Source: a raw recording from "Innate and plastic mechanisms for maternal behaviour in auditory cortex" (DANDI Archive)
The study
The authors image calcium in excitatory or inhibitory neurons of the auditory cortex of female mice during pure tones, recorded pup distress calls and calls morphed in tempo. Virgin females can learn to retrieve isolated pups while co-housed with a mother and litter; the study asks how much of the cortex's sensitivity to calls is innate and how experience and oxytocin shape it.

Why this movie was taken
The collection follows mice across stages of co-housing (naive baseline, first retrieval, 24 h later), with retrieval tested every 12 h. This virgin (listed as C57BL/6) had just begun to retrieve. In vivo two-photon imaging of a calcium indicator (name not recorded) in inhibitory neurons; cells brighten as calcium rises with firing. Prototypical calls (most common interval between syllables) and non-prototypical calls were played; the session name suggests j1a, j8a and j3a, but sound times are not stored. One grey panel, 3.9 frames per s, 58.62 s (raw frames 349-582 of 1220). Running mean of 5 frames (1.3 s) and slight smoothing blur fast changes; fine flicker is photon noise. Fixed contrast, no motion or bleaching correction, scale unknown, possibly rotated or mirrored. The excerpt may be uneventful.

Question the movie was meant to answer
Do inhibitory neurons change brightness while pup calls are played at this stage, and if so which cells, when and for how long?

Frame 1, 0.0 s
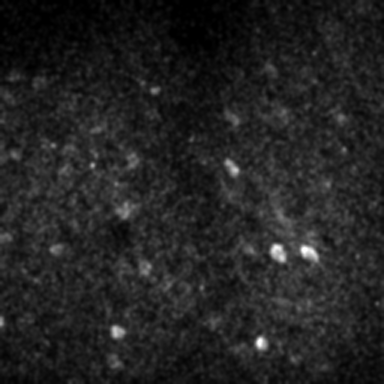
The auditory cortex of this newly retrieving virgin female holds a sparse population of GABA-releasing interneurons, and the calcium indicator reports on these cells alone. Spikes open voltage-gated calcium channels, calcium enters the soma, and the indicator brightens, then fades over roughly a second or more as calcium is pumped out. In other work, interneurons receive sound-driven excitation from thalamus and neighbouring pyramidal cells and in turn limit how strongly and how long pyramidal cells fire; pairing calls with oxytocin can shift that balance. The recording asks whether prototypical and tempo-shifted pup calls recruit these cells once retrieval has begun.

At the start, a few interneurons stand out strongly: two neighbouring somata, a rounder one below them and a few moderately bright cells elsewhere. Many others are barely above the neuropil, the haze of fine dendrites and axons, as expected for a quiet or weakly labelled majority. One faint soma is a ring, probably because its nucleus excludes indicator. The brightest somata look more filled, so they could be firing tonically, carrying more indicator or lying closer to focus; one frame cannot separate these. The dark, cell-poor stretches are probably blood vessels or their shadows. This frame is therefore a reference, not evidence of a call response.

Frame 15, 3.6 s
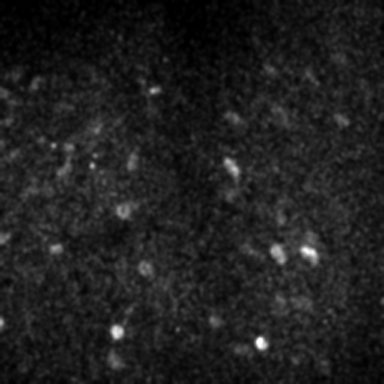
Calcium probably rises together in a small subset of interneurons within the first second, while it falls in one cell of the bright pair. Across the dark gap, a small soma more than doubles in brightness by 0.8 s, stays high until about 3 s and is nearly halfway back by 3.8 s. The bright lower-left cell gains about 60% by 2.3 s and holds most of it, and a faint soma between the two lower cells doubles by 1.5 s, then fades. Fast rises with decays over one to two seconds suit short bouts of firing, as channels admit calcium and pumps then remove it. The small soma and lower-left cell also brighten within nearly unchanged outlines, and the field hardly shifts sideways.

The pair's left cell dims by about a third by 3 s while its partner and the round cell below stay bright, so the loss is not field-wide. The neuropil above the pair fades too. A thin process, probably a dendrite, appears at the lower-left cell, and some somata show clearer nucleus-sparing rings, so a small focal change may contribute. This is a candidate subset response; without sound times it cannot be linked to a call.

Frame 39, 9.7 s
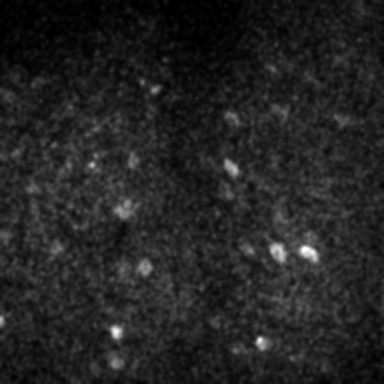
Calcium falls back in the interneurons that rose in the opening seconds, and no new shared rise replaces it. The small soma across the dark gap reaches its faint resting level by about 4.6 s. The bright lower-left cell loses more than half its signal by 5.4 s, regains only part of it by 6.7 s and is still climbing at 9.7 s. These declines take one to two seconds, compatible with clearance as firing stops. The soma between the two lower cells fades more slowly, over about 4 s, so tapering activity or focal drift is likelier there.

The round cell dips with the lower-left cell around 5 s, but recovers fully by 6.9 s, holds until about 7.5 s and then loses some 40% by 9.7 s. The shared dip could be a pause in firing or a brief axial movement, and ring-like somata do change outline over this period, although the field holds its position sideways. The two neighbouring bright somata persist throughout, which implies repeated firing or high indicator content, and the left one does not continue its earlier fall.

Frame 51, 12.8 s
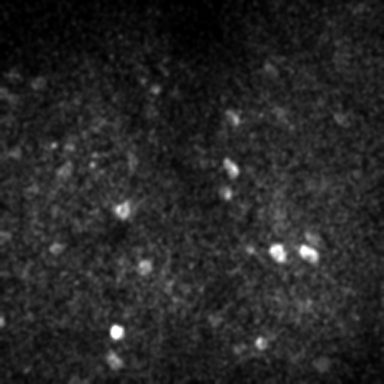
Many interneurons brighten over the last second or so, a broader candidate for shared recruitment than the subset rise in the opening seconds, although a change in focal depth could explain much of it. From about 11.8 s, a previously faint soma below the elongated cell emerges and has more than doubled by 12.8 s, and a diffuse cell across the dark gap sharpens into a bright, nucleus-sparing soma with about twice its signal. The left cell of the bright pair, paler at 9.7 s, gains nearly half and looks more filled. The bright lower-left cell started rising earlier, by 10.2 s, so the increases do not share one onset.

Calcium entry during firing could brighten these somata, perhaps through common excitatory drive. But other faint somata appear while an elongated one fades, and the cell below the lower-left soma changes outline, as expected if axial movement brings different planes into focus; the field itself hardly shifts sideways. The round cell brightens around 11.3–11.8 s, then dims while the others rise. Without sound times, none of this can be assigned to a call.

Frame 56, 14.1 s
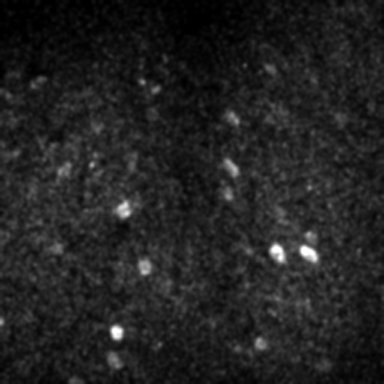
Most interneurons that brightened around 12 s keep their raised signal, so if firing caused the rise, it continues beyond a single brief burst. The sharpened soma across the dark gap stays at about twice its earlier brightness, the nucleus-sparing ring below it is still climbing, and the left cell of the pair stays well above its 9.7 s level while the right cell is also high. Only some members fade: the soma below the elongated cell loses about a quarter of its signal from 13.3 s, the elongated cell weakens and the lower-left cell begins to ease. Continued excitatory drive with unequal firing among cells could produce this mixture.

Axial movement remains a strong alternative. The soma that sharpened across the gap becomes more filled at nearly constant brightness, and the cell below it looks more ring-like, as different sections through the same cells would. The round cell below the pair keeps falling while its neighbours stay raised, an opposition a changing plane explains easily. The field hardly moves sideways, which limits lateral shift but does not exclude movement in depth. The event is therefore longer than it first appeared, and it still cannot be tied to a call.

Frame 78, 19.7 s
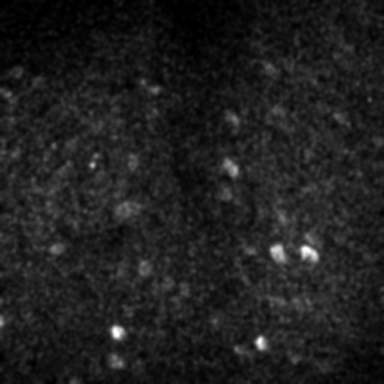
A small subset of interneurons brightens together around 16.5–18 s, the same two-cell combination that rose in the opening seconds. The small soma across the dark gap triples between 15.9 and 17.4 s, and the bright lower-left cell doubles from its dip at 15.6 s to a peak at 18.2 s. The round cell below the pair also rises, peaks near 17.4 s, dips at 18.9 s and is rising again at 19.7 s. The small soma and lower-left cell keep their positions and broadly the same outlines, so calcium entry is a better explanation here than focal drift. Shared excitation could recruit them together, though firing itself was not recorded.

The larger group from 12–14 s declines at the same time. The soma that had sharpened across the gap loses nearly two thirds of its signal by 19.7 s and becomes a broad, pale-centred patch, the ring below it dims even after a late peak at 14.8 s, and the pair's left cell weakens from about 17 s. That is slow for clearance after one burst and includes changes of outline, so tapering activity or axial drift is likely. A response confined to a few cells is possible; no sound time links it to a call.

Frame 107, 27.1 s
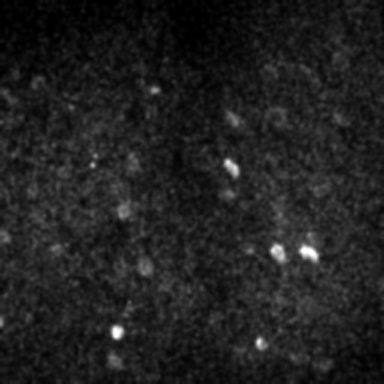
Calcium follows separate courses in individual interneurons, with no shared rise to suggest a population response to a call. The bright lower-left cell loses much of its signal to a minimum near 21.5 s, while the round cell below the pair only dips at 21.2 s and is strong again at 22.3 s. The lower-left cell then gives two distinct rises, peaking near 24 s and climbing once more by 27.1 s after a dip at 26.1 s, whereas the round cell declines from 23 s to a low near 25 s and recovers only partly. Separate bouts of firing could explain these repeated rises and falls, but so could axial movement if the somata lie at different depths.

The elongated cell near the dark gap also rises twice, near 23.6 s and again near 27 s, with a clear dip between, so intermittent firing fits better than one sustained bout. Its outline tightens at the peaks, however, the notch in the right cell of the pair largely closes, its partner looks paler inside, and the broad patch across the gap becomes compact. Changing focal depth therefore remains a strong alternative.

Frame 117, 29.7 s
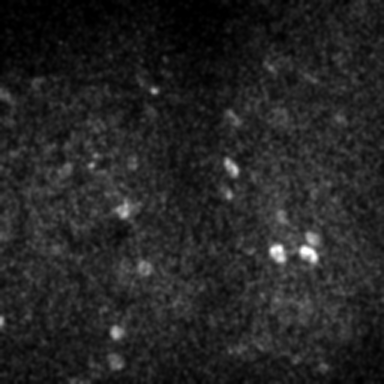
Several interneurons rise together in the last second while the round cell below the bright pair disappears, resembling in part the combination seen around 12–14 s. The soma touching the pair's right cell more than doubles between about 28.9 and 29.7 s and is still climbing. The pair's left cell gains about a quarter, and across the dark gap a ring-like soma strengthens from about 28 s and becomes star-shaped. The soma below the elongated cell also condenses. Calcium entry could produce the abrupt rise, and shared input could recruit the group.

Anatomy argues for a large focal contribution. The round cell drops from bright at 27.1 s to a faint, uneven ring by 28.4 s and is almost lost by 29.7 s, as a cell leaving the plane would be; falling calcium alone should dim the same outline. The star shape suggests that dendrite bases have entered focus. The recurrence of rising and falling members would follow naturally if the tissue revisited one depth, though recurrent network activity could do the same. The lower-left cell dips to its weakest near 28.9 s and then recovers slightly. No call-locked recruitment is evident.

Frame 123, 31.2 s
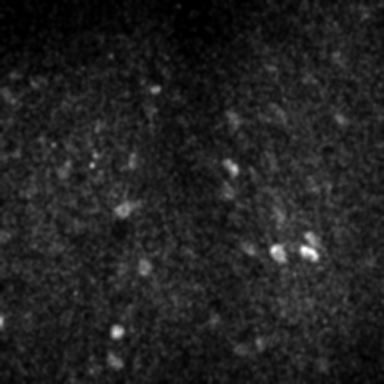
The brief group rise around 30 s is now subsiding, and its leading cell shows a time course that calcium could follow. The soma touching the pair's right cell peaks near 30.2 s and has lost about a third of its signal by 31.2 s. The pair's left cell falls by about a quarter over the same second, and its partner weakens slightly. Clearance as firing slows would give such a decline, stretched by the 1.3 s averaging.

Movement in depth remains at least as likely, because the touching soma also narrows and the round cell below the pair remains almost absent. The soma below the elongated cell turns from a compact spot into a diffuse patch, and the star-shaped soma across the dark gap loses its points and becomes dimmer, consistent with dendrite bases having passed through focus. The soma beside the pair's left cell emerges from about 30.5 s while these others decline, and the lower-left cell strengthens modestly, so not all cells follow one course. Passage through one plane and back could explain the paired gains and losses, but firing in a few cells cannot be excluded.

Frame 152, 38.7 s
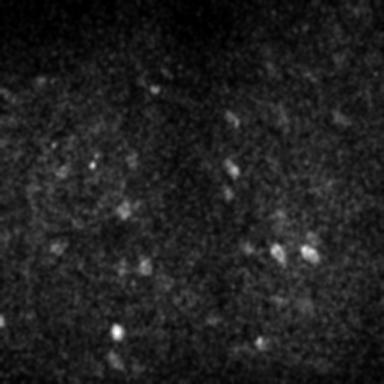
The round interneuron below the bright pair returns and then gives a compact rise and fall, a good single-cell candidate for a bout of calcium entry. It emerges slowly from 32 to 34 s, as a cell re-entering focus might, and dips by 35.1 s. It then doubles within about 1 s to a peak at 36.3 s and loses more than half of that by 38.7 s. During this second rise its position and outline barely change, which favours calcium over focus, whereas its slow return favours the tissue coming back to an earlier plane.

The lower-left cell peaks separately near 34.6 s, so the two do not fire as one group. The nucleus-sparing ring across the gap dips at about 36 s and gains roughly half by 37.6 s while looking more filled, which could combine firing and focus. The soma touching the pair's right cell rises modestly again near 33.5 s, then declines. The pair itself persists but both members weaken together by roughly a fifth to a quarter by about 38.3 s. Firing could be tapering in both, or a small shift in depth could dim them together; no shared rise appears.

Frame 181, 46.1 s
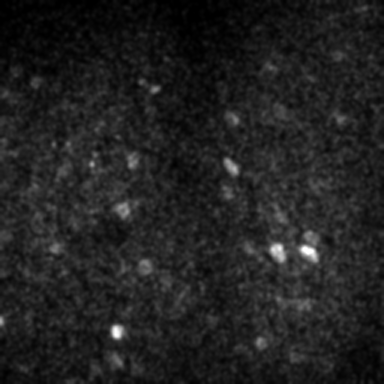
Several interneurons rise together around 42–44 s as the round cell below the bright pair dips, resembling the combinations of about 13 and 30 s. The soma below the elongated cell roughly doubles by 43.3 s, the star-shaped soma across the dark gap strengthens, and the cell below the lower-left soma, the touching neighbour and the pair's right cell are all raised. Shared firing could recruit such a group repeatedly. A tissue plane revisited several times would also make one set brighten as another fades, and that is probably the simpler account, because the right cell becomes crescent-shaped over the same interval.

The round cell rises briefly at about 41.2 s and again at 44.5 s, with a low at 42.7 s between, and ends as a weak, nucleus-sparing ring by 46.1 s. Two short firing bouts are possible, but the loss of its filled core favours part of the change coming from depth. The bright lower-left cell is low from about 43.3 to 45.3 s, then climbs quickly by 46.1 s. The left cell of the pair loses its paler centre. Recruitment by a call remains unsupported without sound times.

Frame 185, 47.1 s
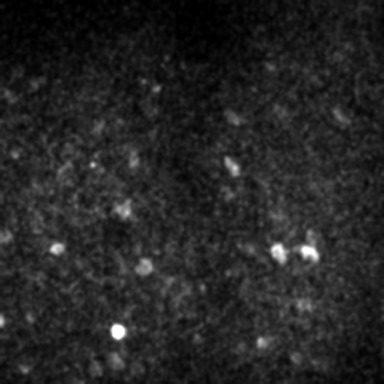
The small soma across the dark gap and the bright lower-left cell brighten together, as they did in the opening seconds and around 17 s, making this recurring pair the clearest candidate for shared calcium entry. The small soma, near its faint resting level at 45.8 s, gains more than threefold by 47.1 s. The lower-left cell starts slightly earlier and nearly doubles between 45.8 and 47.1 s. The nucleus-sparing ring between them gains about two thirds, and a faint soma far below the pair begins to emerge. A near-instant onset would look like such a ramp after the 1.3 s averaging, so a burst driven by common excitation is plausible.

Focal depth may also change. The star-shaped soma regains its points, the pair's right cell becomes crescent-shaped and its touching neighbour fades, while the somata begin a very small sideways shift. However, the first two joint rises occurred while the tissue held its sideways position, so movement is not required for this combination. The pair itself gains only modestly and other somata dim. This is at most a subset response and cannot be attributed to a call without sound times.

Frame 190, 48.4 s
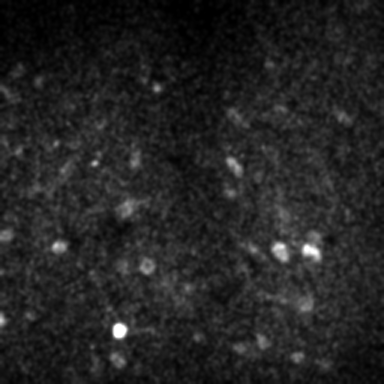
Calcium is probably clearing in part of the subset that brightened by 47.1 s. The small soma across the dark gap peaks at 47.5 s and loses about a quarter of its signal by 48.4 s, and the nucleus-sparing ring below it fades by a similar share as its dark nucleus becomes clearer. Those declines fit clearance after a short burst. The bright lower-left cell stays very bright, so it could still be firing, though its soma is too close to saturation at this contrast to show small changes. A faint soma far below the pair peaks slightly later, near 48.1 s, giving the group staggered rather than identical courses.

Tissue movement is now evident: the somata shift together, from a few hundredths to roughly a fifth of a soma width over the interval. The star-shaped soma dims and loses its points while a thin process, probably a dendrite, appears, and another appears beside the lower-left cell. The pair's left cell weakens and looks rounder as the touching neighbour reappears. The decline therefore mixes possible clearance with changing focus, but the rise itself began before most of this sideways movement.

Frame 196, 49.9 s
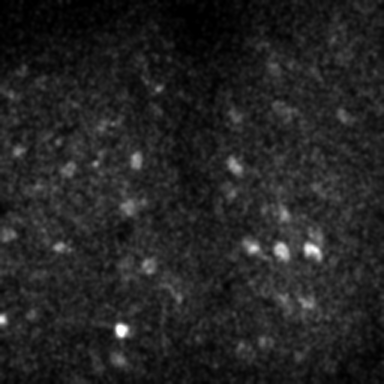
Tissue movement through the focal plane probably explains most of this interval, although one interneuron remains a candidate for firing. The soma just left of the bright pair, which also emerged around 31 s, strengthens from a faint streak at 48.4 s to a bright, asymmetric body by 49.1–49.4 s, then holds. Calcium entry could drive that climb, but a fine process becomes visible at its base as it brightens, so its cell body may simply be moving into focus.

Elsewhere the evidence for a focal shift is stronger. A thin, curved process, probably a dendrite, replaces diffuse neuropil near the nucleus-sparing ring by 49.4 s, while the ring's dark nucleus becomes less distinct. Across the gap from the pair, some faint somata become compact, while small cells below the pair fade. The bright lower-left cell shrinks slightly but stays intense. The pair remains bright without a shared rise, so population recruitment by a call is still unsupported.

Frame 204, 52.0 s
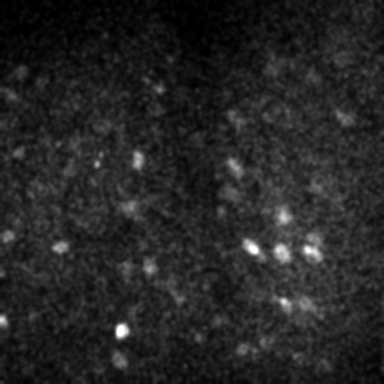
The interneurons around the bright pair give a local, staggered set of rises, which could be calcium entry in a few neighbours but again comes with signs of a focal shift. The soma left of the pair, which seemed to level off by 49.4 s, climbs again from about 50.7 s and by 51.7 s is at least as bright as the pair. A rise extending over some 3 s suggests repeated firing more than one burst, yet its soma also becomes a smoother spindle continuous with its process, as a better-centred cell would.

Below the pair, a faint streak becomes a compact bright soma by 51.7 s while its neighbour spreads into a dim, pale-centred patch. The right cell of the pair weakens and becomes two-lobed as its touching partner gains a ring-like outline. These opposite changes favour movement in depth. The soma above the pair strengthens late, around 51.7 s, whereas the bright lower-left cell stays steady, so recruitment is not field-wide.

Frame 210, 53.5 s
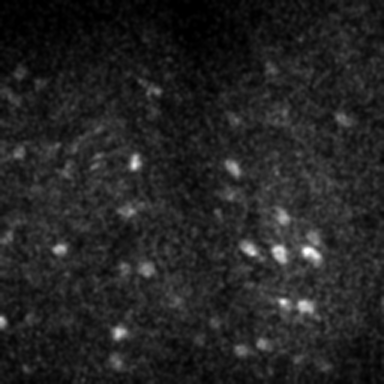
Brain movement again probably accounts for most of this interval, although calcium may be falling in the soma left of the bright pair. That soma loses about a third of its signal between 52.0 and 53.5 s, a pace that fits clearance after firing stops. The soma above the pair instead strengthens until about 52.7 s before fading, so the two do not share one course. The bright lower-left cell drops by about 40%, mostly after 52.5 s, and the small soma across the dark gap peaks near 52.5 s and eases slightly. That separates these two cells, which had often brightened together, and could reflect different firing or different depths.

The anatomy favours a change of plane. The somata slide partway back toward their earlier positions, from about a third to a sixth of a soma width away, the pair's right cell returns to a crescent, and the pale patch below the pair condenses into a compact soma with twice its signal. Across the gap, two puncta smear into short streaks among faint arcs, either fine processes entering focus or motion blurred by averaging. The left soma's decline alongside this movement weakens the earlier suggestion of repeated firing, and no common call-related rise appears.

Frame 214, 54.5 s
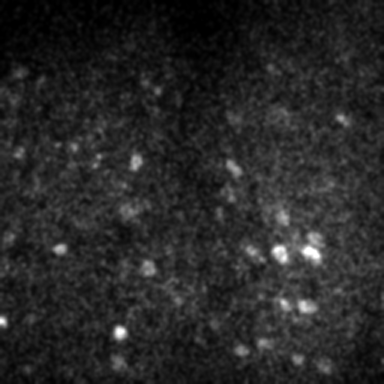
The soma left of the bright pair has lost about three quarters of the signal it gained after 48.4 s, bringing a rise and fall of about 6 s near its end. It dims steadily to a faint, broken streak by 54.5 s. The fade is plausible for calcium clearance as firing tapers off, but it also mirrors the way the soma entered view as a streak, so passage through the focal plane remains at least as likely.

Its neighbours do not follow it. The pair brightens modestly and looks fuller, while the touching cell gains signal and a clearer, pale-centred outline. The bright lower-left cell recovers much of its loss, rising by about 40% within the second and becoming rounder. Far below the pair, several faint somata emerge together, and across the gap a soma dims and opens a paler centre. The short streaks there resolve back into puncta as the arcs vanish, favouring motion blur over fine processes. A growing group of gains alongside the left soma's loss could be recruitment of some cells, but the tissue is still displaced and a moving plane would produce the same mixture. No sound time links either change to a call.

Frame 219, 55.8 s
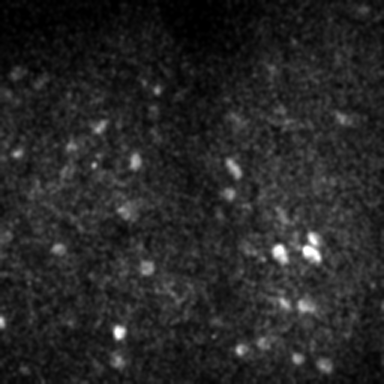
Interneurons across much of the field brighten together and reach a common maximum near 55.8 s, the broadest shared rise so far, although tissue movement probably contributes heavily. The cell touching the pair's right member gains more than half again over about 1 s and approaches the pair in intensity. The soma below the elongated cell nearly doubles, three small somata far below the pair strengthen, and across the gap a previously indistinct soma emerges strongly from about 55.0 s. The pair is also near its upper range. Shared excitatory drive or a change of arousal could recruit so many inhibitory cells within a second.

Other cells fall as these rise: the soma left of the pair nearly vanishes, the one above it thins to a faint streak, and the small soma across the gap dims. The touching cell changes from a broad, pale-centred outline to a narrower, filled oval, whereas calcium alone should brighten the same outline. The tissue also remains displaced by more than a tenth of a soma width. A new focal plane would explain both the gains and losses, so this is a candidate population event that sound times and depth correction would have to test.

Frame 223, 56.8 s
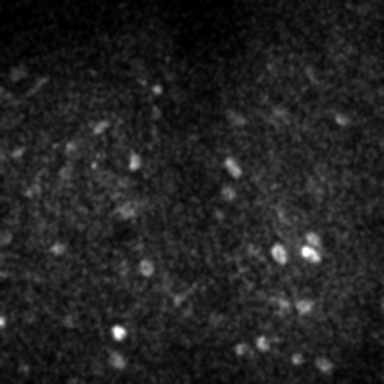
The broad group that peaked near 55.8 s now fades together, while several interneurons come to be cut nearer mid-soma. The touching cell loses about a third of its signal after 56.1 s and broadens with a paler centre. The soma below the elongated cell, the small somata far below the pair and the soma that emerged across the gap all decline over the same second. Calcium clearance after common firing could end the rise in this way, but the touching cell's return to its earlier outline weakens that reading.

The pair's left cell changes gradually from filled to a clear ring and loses about a quarter of its signal by 56.6–56.8 s. The soma below the elongated cell, one below the pair and one across the gap also become more ring-like. The plane would then be passing through indicator-free nuclei instead of cytoplasm above or below them, as the somata continue to return toward their earlier positions. A forked process, probably dendritic, becomes clear across the gap. The round cell below the pair strengthens as its neighbours dim, and the bright lower-left cell stays intense. A brief shared response is possible, but the anatomy makes movement in depth more likely.

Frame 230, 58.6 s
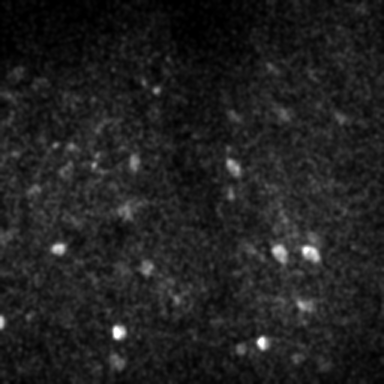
Two familiar interneurons rise strongly but at different times, giving separate candidates for calcium entry and no shared call response. The round cell well below the bright pair, which dominated early and was nearly absent around 52 s, nearly doubles from 56.8 s and holds from 57.9 s. Its return accompanies the tissue's approach to its earlier position, so re-entry into focus is a strong alternative to renewed firing. Across the gap, the small soma that rose in the opening seconds and around 17 and 47 s more than doubles from 57.6 s to 58.6 s. On those earlier occasions the lower-left cell rose with it; this time that cell was already bright and barely changes, so the two are only partly coupled.

Focal depth is changing too. The pair's left cell loses its dark nucleus and fills by 58.6 s without becoming much brighter, reversing the earlier section through mid-soma. The touching cell nearly disappears, the soma below the elongated cell narrows to a streak, and the forked process fades. The group that peaked together near 55.8 s stays low. Without sound times or depth correction, these rises cannot be assigned to calls.

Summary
Interneurons in auditory cortex fire when thalamic and neighbouring pyramidal cells excite them. Calcium then enters their somata, the indicator brightens, and pumps clear the calcium. In other work, their GABA release limits pyramidal responses to sound.

Here a few interneurons dominated a faint majority. The neighbouring pair stayed bright throughout, varying by up to about a third. Three patterns stood out. First, the small soma across the dark gap and the lower-left cell rose together at 1–3 s, 17–18 s and 46–48 s; the first two rises came while the tissue held its sideways position. Second, a larger group, including the pair's left cell, its touching neighbour and somata near the gap, was raised for several seconds from 12.5 s, and parts of it rose again near 30 and 43 s as the round cell below the pair fell. Third, the tissue shifted sideways by about a third of a soma width between 47 and 50 s. Somata left of, above and below the pair then rose, and about half of the followed cells peaked together near 55.8 s. The round cell was strong until about 8 s and again near 20, 22 and 36 s, almost absent near 30 and 52 s, and returned after 57 s. The lower-left cell fluctuated, then stayed strong from 46 s except for a dip near 53.5 s.

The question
The movie answers the question only in part. Individual interneurons do change brightness, for about one to several seconds, but none can be tied to a call because sound times are missing. The best candidates are the joint rises of the small soma and lower-left cell at 1–3 and 17–18 s, because their outlines changed little and the field stayed still; their third rise, at 46–48 s, began as movement was starting. The round cell at 35–38 s is a good single-cell candidate. The small soma's rise at 57.6–58.6 s is a further event in that same cell. The group rise at 12–16 s could be shared firing or movement in depth. The left soma at 48.4–54.5 s and the broad peak at 55.8 s are weaker, because tissue displacement accompanied them. Sideways stability does not exclude axial movement: shifts of several microns occur in awake mice, though somata usually change less than small structures [PMC7318612]. The movie neither excludes weak or sparse responses nor distinguishes prototypical from non-prototypical calls.

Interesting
1. The pair is also among the brightest cells in another recording of the same field at this stage and in one made 24 h later. The persistence is therefore stable across sessions, but tonic firing, unusual buffering and high indicator content remain possible. Cell-attached recording, an activity-independent marker and subtype staining would separate these.

2. The small soma and lower-left cell are correlated until 47 s (r = 0.58), more than when one trace is shifted in time (at most 0.37), and positively correlated in both other recordings (0.54 and 0.39). They might share input. The pair was chosen after seeing the movie, so this is a lead, not proof; repeated trials with sound times and depth-corrected imaging would test it.

3. In the other same-stage recording, sideways movement in a similar direction again brings up the somata left of, above and below the main pair, favouring a change of plane. Yet the left soma also brightened there while the field was still, without changing outline, so it can probably be active independently of focus. If the mouse was awake, arousal could add to both effects: in other work, arousal raises activity in some auditory-cortex interneurons and lowers it in others [PMC10216262]. Fast multi-plane imaging with a structural fluorophore, pupil and running measurements, and silent trials would distinguish movement, state and sound.

